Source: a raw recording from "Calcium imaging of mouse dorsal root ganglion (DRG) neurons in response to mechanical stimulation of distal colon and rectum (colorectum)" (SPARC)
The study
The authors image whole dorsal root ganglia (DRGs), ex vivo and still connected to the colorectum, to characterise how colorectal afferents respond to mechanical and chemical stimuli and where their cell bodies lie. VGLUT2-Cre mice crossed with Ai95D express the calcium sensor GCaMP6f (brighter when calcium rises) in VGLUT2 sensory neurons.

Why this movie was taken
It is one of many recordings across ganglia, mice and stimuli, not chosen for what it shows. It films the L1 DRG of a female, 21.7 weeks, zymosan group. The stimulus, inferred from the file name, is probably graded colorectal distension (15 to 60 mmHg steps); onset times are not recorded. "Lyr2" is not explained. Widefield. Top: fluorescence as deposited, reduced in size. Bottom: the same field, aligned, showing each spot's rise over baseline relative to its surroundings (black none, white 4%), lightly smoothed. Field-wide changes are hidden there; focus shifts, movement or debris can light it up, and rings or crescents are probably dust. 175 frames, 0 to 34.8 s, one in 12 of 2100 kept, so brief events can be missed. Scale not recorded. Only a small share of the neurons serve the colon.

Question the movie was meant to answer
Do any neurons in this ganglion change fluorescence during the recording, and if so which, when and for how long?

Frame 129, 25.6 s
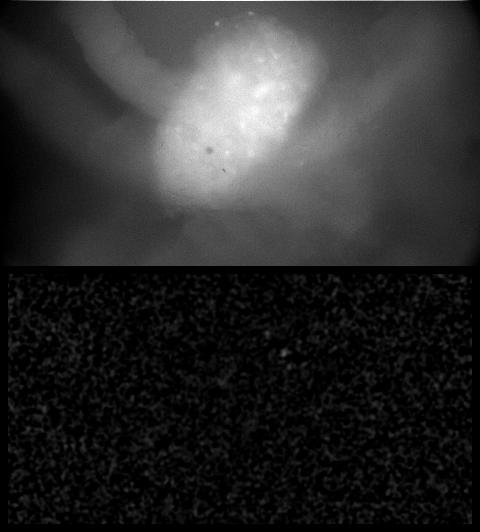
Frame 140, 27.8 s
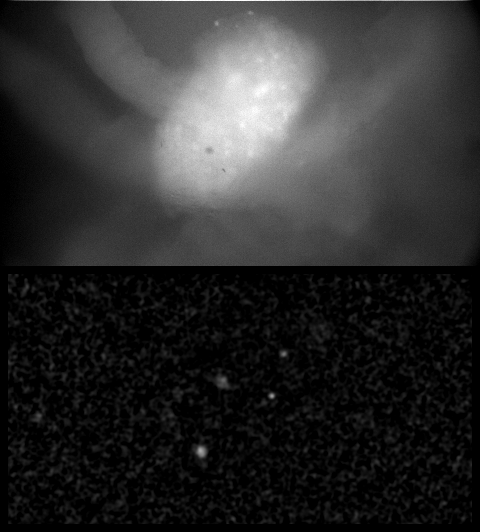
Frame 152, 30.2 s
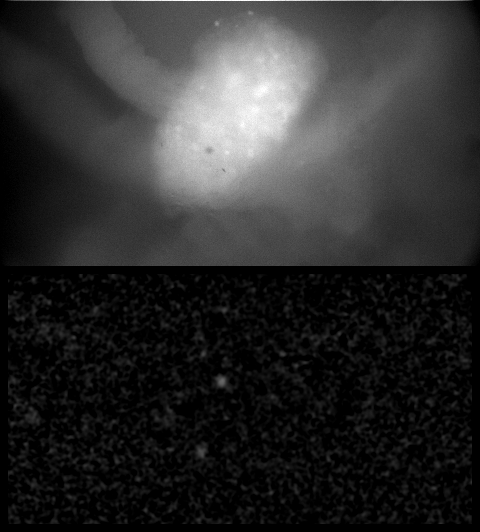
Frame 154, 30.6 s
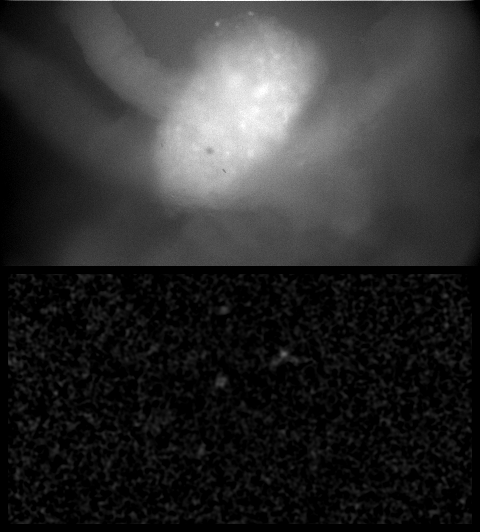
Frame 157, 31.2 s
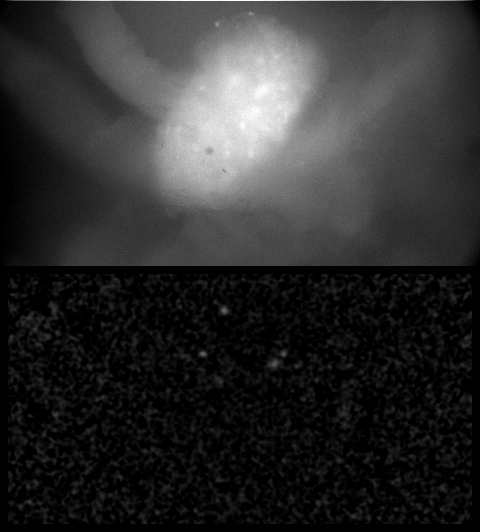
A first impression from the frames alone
Longest mid-ganglion calcium episode is bracketed by the tissue displacement. Seen: the ganglion is displaced from about 25.6 to 30.4 s. The broader mid-ganglion neuron starts to rise at 25.4-25.8 s, stays raised with fluctuations, and fades from 30.2 s to a faint remnant by 31.0 s. Its earlier events lasted about 1-2.5 s; this one lasts over 5 s and matches the displacement at both edges. Inference: it could be a slowly adapting distension-sensitive afferent. The signal builds while position is constant and falls smoothly, unlike a pure movement step. Against it: the same cell fired at 22.8-24.6 s with no displacement, so overlap by chance is possible.

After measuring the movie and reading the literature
A neuron brightens while the ganglion is displaced
One neuron in a mouse spinal ganglion stays bright for about five seconds while the tissue is displaced, probably by the strongest inflation of the colon; in one further recording it again brightens at that moment but stops two seconds early.

The first reader saw one neuron stay bright while the ganglion was displaced, and guessed it was a slowly adapting distension-sensitive afferent. The test that would decide this, alignment to a pressure log over many repeats, cannot be run: no log exists and only one other distension recording of this ganglion is available.

The observation holds for 1 cell in this movie. The raw panel shows one square step in position from about 25.5 to 30.3 s, under half a pixel of the reduced frame. The soma, measured on motion-corrected raw images, is above 1% from 25.6 to 31.0 s, its longest event but not its tallest. Position creeps during the plateau, so it is not constant as the reader thought.

Processing did not make it. The signal is in the raw panel without alignment (1.88%); sliding a static image gives -0.1%, against 2.1% observed; 465 controls reach at most 1.1%, and neighbours do not follow. Keeping one frame in 12 could hide short events and blur onset timing by 0.2 s, but could not create a five-second rise.

Measurements against the link: onset in this movie is not significant (p 0.154); the window p of 0.029 is uncorrected, and 3 of 15 active spots pass it. The cell also fires before any step in the second recording, misses some inferred weaker steps, and locks to the four-step sequence only marginally (p 0.057, 0.074). Higher activity in the two shear movies is not significant.

For it: in the second distension recording the tissue makes the same step at 25.2-30.0 s, absent from the two shear recordings. The same place has its largest event there, 4.3%, starting with the step (onset p 0.034, window p 0.011), again not movement (motion-only -0.19%). Joint window p is 0.0013, about 0.02 after allowing for 15 spots. But it ends two seconds before the tissue returns: the rise repeats 1 of 1, the plateau 0 of 1. Slow adaptation is therefore not established.

Seen: a local calcium-like rise during the displacement, in 2 of 2 recordings. Untested: pressure, gut origin, traction on the nerve. I conclude this is probably (0.7) a colorectal afferent excited by strong distension on top of irregular ongoing activity. The claim covers this cell only.

Such responses are what the nearest paper opened, PMC7991386, and its 2019 predecessor PMC6513768 describe and classify, with 5-s steps and displacement of tens of micrometres. The finding is ordinary. What is left is the unequal duration across two trials, too few to support a claim.

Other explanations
1) Chance overlap of ongoing bursting with the step, about 0.18: for, irregular firing in all four L1 movies, modest p values, 3 of 15 active spots passing the window test in the main movie; against, the largest Lyr1 event at the same step. 2) Movement or focus artefact, about 0.03: against, motion-only -0.10% and -0.19% in the two movies, 465 and 285 controls, quiet neighbours, earlier bursts without comparable shift; a purely axial shift acting on this soma is not fully excluded. 3) Traction on nerve or ganglion, not gut endings, about 0.09: displacement and pressure are confounded; 12 of 15 active spots do not pass, and the Lyr1 response ends while displacement persists, but neither rules it out. 4) Excitation through colon contraction evoked by distension: a variant of the best explanation, fits the slow build and variable duration; not testable without a pressure record.

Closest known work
Nearest: PMC7991386 (opened): same group and preparation, 5-s steps, L1 within its thoracolumbar set, displacement described; differs in using males and classing cells by threshold. PMC6513768 (opened): 791 lumbosacral neurons with GCaMP6f, same 5-s steps, same classes; Fig. 3B caption describes this kind of response; differs in ganglion level and microscope. Left as new: at most the unequal duration of one cell's response in two trials. PMC3791392 (title and opening only): stretch-activated firing of spinal afferent endings in mouse colon. PMC6288476 (title and opening only): review of colorectal afferents.

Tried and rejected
Movement artefact. Lyr1 and Lyr2 distension files as two simultaneous focal planes of one recording: rejected because the traces of this and other cells differ. A population response at the step: 3 of 15 active spots pass the window test in the main movie, 0 of 15 the onset test; the spot at y130 x271 does not repeat in Lyr1 and that at y186 x201 rises about 2 s late. The third main-movie spot (y126 x180) was not followed up. Four-step locking: marginal. Muscular-mucosal class from shear: not significant. Not possible here: pressure log, full-rate frames, more repeats.

